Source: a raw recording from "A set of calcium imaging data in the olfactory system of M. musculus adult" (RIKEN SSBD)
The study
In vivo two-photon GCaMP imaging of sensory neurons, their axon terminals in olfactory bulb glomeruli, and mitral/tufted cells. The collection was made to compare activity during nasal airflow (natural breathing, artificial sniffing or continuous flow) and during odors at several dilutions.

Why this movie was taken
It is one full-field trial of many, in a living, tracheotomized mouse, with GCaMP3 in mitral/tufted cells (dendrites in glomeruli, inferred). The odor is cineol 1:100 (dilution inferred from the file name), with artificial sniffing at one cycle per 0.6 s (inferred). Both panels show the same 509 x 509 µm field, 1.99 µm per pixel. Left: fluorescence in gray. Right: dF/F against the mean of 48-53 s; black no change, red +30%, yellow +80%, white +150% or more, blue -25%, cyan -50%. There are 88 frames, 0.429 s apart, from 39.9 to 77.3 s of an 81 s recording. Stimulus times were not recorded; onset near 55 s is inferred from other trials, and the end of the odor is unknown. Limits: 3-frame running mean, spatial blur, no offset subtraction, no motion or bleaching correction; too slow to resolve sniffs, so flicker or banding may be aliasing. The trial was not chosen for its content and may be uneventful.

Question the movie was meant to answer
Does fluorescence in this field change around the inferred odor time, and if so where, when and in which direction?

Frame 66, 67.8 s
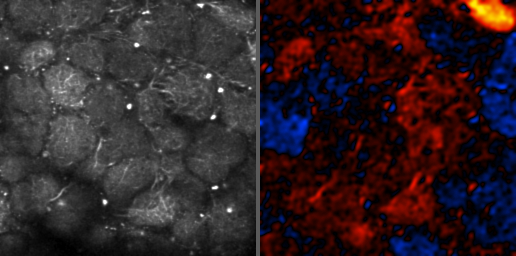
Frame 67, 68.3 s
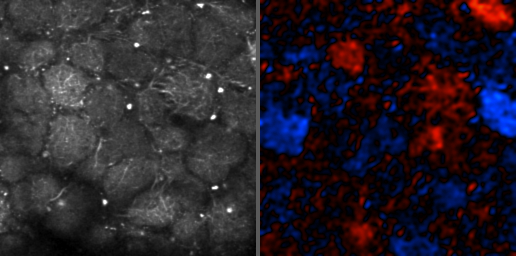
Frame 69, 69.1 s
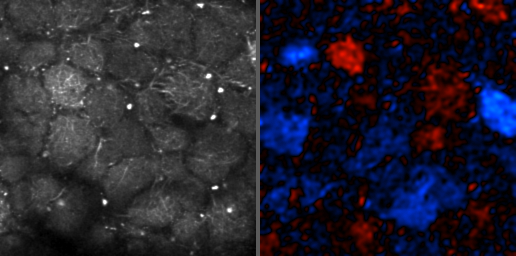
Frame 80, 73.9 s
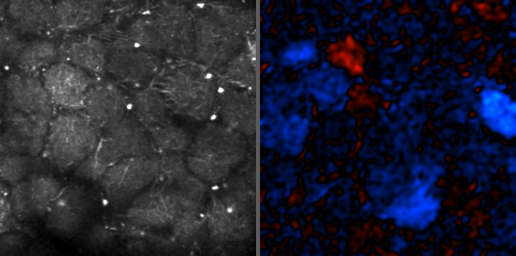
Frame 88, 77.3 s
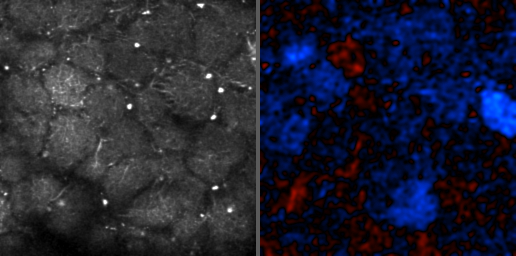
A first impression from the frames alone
A glomerulus nearly silent during the odor becomes active at offset and stays active for about 9 s. Frames: this tuft shows little change during the 12 s response, then fills with calcium as its neighbors collapse (about 15% at 68.3 s, about 22% at 69.1 s, still about 7% at 77.3 s). Its adjacent responder falls about 20-24% below reference over the same period. The rise fills one tuft and far outlasts the roughly 1-2 s pre-odor bursts. The notes record the same event in two repeat trials. Knowledge: periglomerular and short-axon cells can inhibit neighboring glomeruli. Inference: release from inhibition, direct offset drive, or a late sensory response to residual odor. Post-offset activity is known elsewhere, so the interest lies in its duration and in the paired opposite neighbor.

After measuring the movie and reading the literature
One odor map unit activates when odor ends
In one living mouse's olfactory bulb, one of 29 sampled sites stayed almost silent during a smell of about 12 seconds, then brightened about 25% within a second or so of the apparent end of the smell and stayed raised for at least 9 seconds, in all three trials.

What cannot be tested comes first. No blank, varied-duration, sensory-axon or drug trial exists for this field, and stimulus times were not recorded. So the event is well seen, but its cause is not.

In 3 of 3 trials, one small tuft of mitral/tufted dendrites changes by only a few percent during about 12 s of inferred cineol while its neighbor rises 66-81% early on. When responders collapse at about 67.4-68 s, it brightens by 24, 27 and 29%, and it is still 11-16% up at the end. The step is over ten times the largest pre-odor step. Among 29 hand-placed sites it is the only one with a sustained rise above 10%; 4 of 29 step up at offset beyond their own null, two of them odor-suppressed edge sites mainly recovering. The rise fills the tuft with sharp edges and lights a process at its rim. Shift and blur change little at offset, and bleed from the neighbor has the wrong sign. Frame averaging can soften the onset but not make a 9-s rise; the excerpt's end hides the full decay.

The opposite neighbor is not a special partner. Distant responders undershoot as much or more, to -33%, and before odor the two neighbors do not co-vary.

Release from inhibition fits a tuft that is flat while others are active and rises as they fall. Several measurements count against it. The tuft never drops below baseline during odor. Its quieter odor-period fluctuations are shared by other quiet regions. None of the three clearly suppressed sites shows a sustained rise afterward. Nine seconds is also long for simple rebound. Clearing odor passing through this receptor's effective range, or relief of antagonism, is about equally likely. A flow or valve effect is not excluded: no airflow trace exists, and the aliased sniff signal was inconclusive. Imaging sensory axons in the same glomerulus with varied odor durations and blanks would separate these.

Nearest in print is PMC8474650, which I read in part: 2 of 500 mitral/tufted glomerular measurements were off responses, with such complex types not seen in sensory input. PMC3578271 found 2% OFF among 91 responding glomerular regions and, for juxtaglomerular cells, showed that latency follows odor duration. Off responses occur in some mitral cells but were not detected in external tufted cells. What remains new is the persistence of at least 9 s in one site of one mouse. The source paper was not available; the file name suggests its Figure S4 uses these trials. This is a clean, repeatable new case of a known kind, with mechanism undecided.

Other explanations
1. Late sensory drive: clearing or residual odor passes through this receptor's effective range, or receptor antagonism is relieved. About 40%, equal to the leader. For: slow clearance fits the duration. Against: only 2-4% change at onset, though concentration rises faster than it clears; complex off types not described in sensory input. Missing test: axon imaging.
2. Mechanosensory or valve response to a flow change at odor end. About 10%. For: the study concerns airflow. Against: no comparable event at onset; tracheal pumping should fix nasal flow. The aliased 0.66 Hz component could not show whether sniffing continued (peak ratio pre 0.42-0.92, odor 1.3-2.6, post 0.58-0.65).
3. Delayed onset-timed response coincidentally at 67.8 s. About 5%. Against: coincides with responder collapse in 3 of 3. Missing test: varied duration.
4. Motion, focus, bleed or display artefact. Under 2%. Against: small shift at offset, sharp edges, opposite sign to neighbor, 3 of 3.
5. Special push-pull link with the adjacent responder (not exclusive of the above). Under 10%. Against: distant responders undershoot too; pre-odor correlation -0.03 to -0.10.

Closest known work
PMC8474650 (passages read): nearest. Two-photon mouse mitral/tufted glomeruli: 2/500 measurements an off response, 2/500 off increase then suppression, 28/500 on and off; not seen in input. Same: OFF in glomerular output, rare. Differs: 3-s pulses, 6-s intervals; no off-response duration in the passages read. Left as new: at least 9 s persistence after a roughly 12-s odor, repeated in 3 trials, at one site.
PMC3578271 (passages read): OFF in 3% of responding juxtaglomerular cells and 2% of 91 responding glomerular regions; varied duration proves offset locking. Differs: synthetic dye, typically 2-s pulses, response called transient.
PMC4219419 (passages read): mitral cells occasionally show off responses; none in almost 1000 external tufted cell-odor pairs. Differs: single cells.
PMC3610170 (passages read): apparent offset responses from sniff bursts in awake mice; here sniffing is artificial (inferred).
PMC8059884 (passages read): glutamate input can return slowly after offset; no off-only type in those passages.
PMC8127944 (passages read): cites rebound in tufted cells after inhibition.
PMC7335155 (passages read): antagonism at sensory neurons is widespread; indirect support for rival 1.
PMC11908152 (opened): no match for my offset terms.
PMC5719977 (passages read) and PMC7073388 (passages read): no off response in those passages.

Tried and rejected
Drift, focus, saturation, repeated frames: do not explain the rise. Bleed from the neighbor: wrong sign. Processing: the 3-frame mean can shift or soften onset by about one frame and hides order; it cannot create a 9-s rise. The excerpt ends at 77.3 s and truncates the decay; unsubtracted offset and display gamma make percentages approximate; the reference window cannot create a step. Hidden odor-period suppression of T: not specific. Lag after responder collapse: unresolved. Aliasing test of whether pumping stopped: inconclusive. Special pair: not supported. General rebound of suppressed sites: 0 of 3 sustained. My disks are hand-placed and do not delineate every glomerulus; two are small edge sites.

